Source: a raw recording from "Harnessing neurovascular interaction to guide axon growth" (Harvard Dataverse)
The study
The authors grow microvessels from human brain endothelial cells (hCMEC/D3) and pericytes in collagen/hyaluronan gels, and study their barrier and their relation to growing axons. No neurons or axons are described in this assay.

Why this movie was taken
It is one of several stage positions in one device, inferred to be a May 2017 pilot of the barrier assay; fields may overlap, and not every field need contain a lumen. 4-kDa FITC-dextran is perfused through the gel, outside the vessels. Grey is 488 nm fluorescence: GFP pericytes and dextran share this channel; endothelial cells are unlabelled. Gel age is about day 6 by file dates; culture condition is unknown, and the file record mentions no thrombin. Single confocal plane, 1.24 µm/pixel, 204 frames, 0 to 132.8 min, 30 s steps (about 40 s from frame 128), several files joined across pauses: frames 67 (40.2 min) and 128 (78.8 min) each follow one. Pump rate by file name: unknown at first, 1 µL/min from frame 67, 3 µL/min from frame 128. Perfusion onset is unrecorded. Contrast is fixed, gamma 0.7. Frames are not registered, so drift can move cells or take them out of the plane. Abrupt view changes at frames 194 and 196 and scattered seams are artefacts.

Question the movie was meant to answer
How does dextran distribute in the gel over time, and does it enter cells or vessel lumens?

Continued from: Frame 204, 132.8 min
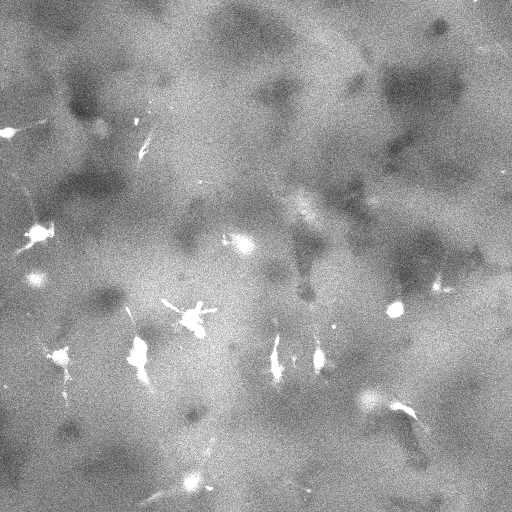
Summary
GFP pericytes, anchored by branched processes in the collagen/hyaluronan gel, stayed in place while 4-kDa FITC-dextran spread through the matrix around them (times here follow the recorded file times). The gel was nearly black until about 10 to 12 min. It then brightened gradually, first on the crowded side and some minutes later on the sparse side, which fits diffusion or slow interstitial flow from a source beyond the crowded side. Neither pump change (first seen at 40.2 and 78.8 min) gave a step or a faster rise in the following half hour. From about 117.3 to 124 min loading ran more than tenfold faster and swept from the crowded to the sparse side in about three minutes; the gel then stayed level to 132.8 min.

As the gel filled, unlabelled volumes appeared as dark patches (from about 30 min), then as narrow bands and a stalk with a knob (about 79 to 121 min). They are probably endothelial cells, cords or tube segments. Several pericyte processes shortened, beaded or faded, most convincingly in the stout multi-branched cell before 66 min. The rigid shift of about 10 µm, mostly at 69.6 min, and the jumps near 126 min came from stage or focus, not cell behaviour.

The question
The movie answers this partly. Dextran distribution is clear: it spreads through the gel from the crowded side and becomes widespread but uneven (21.4, 66.1, 120.5 and 132.8 min). The unlabelled volumes stay darker than the gel from about 30 min to the end, most at roughly 40 to 70% of its signal, so dextran does not equilibrate with them. Their interiors do lighten, but in step with the gel: during the surge they rise by about the same fraction with no measurable lag, and they stop when the gel stops. Slow leak would lag and then continue, so out-of-focus tracer, or quick entry into only part of each volume, is more likely. Pericyte uptake is not evident, but the shared channel and near-saturated bodies make this test weak. Lumen entry is unanswered, because no endothelial wall and separate interior are resolved.

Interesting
1. One curved, slender pericyte lies beside an elongated excluded band (about 110 to 132.8 min), while most others show no such alignment. It could be an early pericyte–endothelial contact, with recruitment still incomplete. Confidence is low to moderate. Stain for CD31 and collagen IV, and take z-stacks.

2. The stout pericyte's long arm shortens from about 63 to 49 µm between about 15 and 66 min, while its body stays put, then holds. Other processes, including the needle-like one and the elongated cell's, bead or thin over the movie. This could be retraction, perhaps from light stress or reduced adhesion. Confidence is moderate to high for shortening, since tilt could contribute, and low for cause. Compare z-stacks of unperfused, low-light controls and label actin and adhesions.

3. Dextran loading accelerates abruptly nearly 40 min after the switch to 3 µL/min. A second position in the same device surges within the same minute, whereas a third rises only a few minutes later and more slowly. A change in supply or flow path is therefore likelier than focus. Confidence is moderate for a real supply change and low for its cause, which no record gives. Repeat with registered z-stacks, logged pressure, a measured inlet concentration, and 4- and 70-kDa tracers at constant and stepped flow.

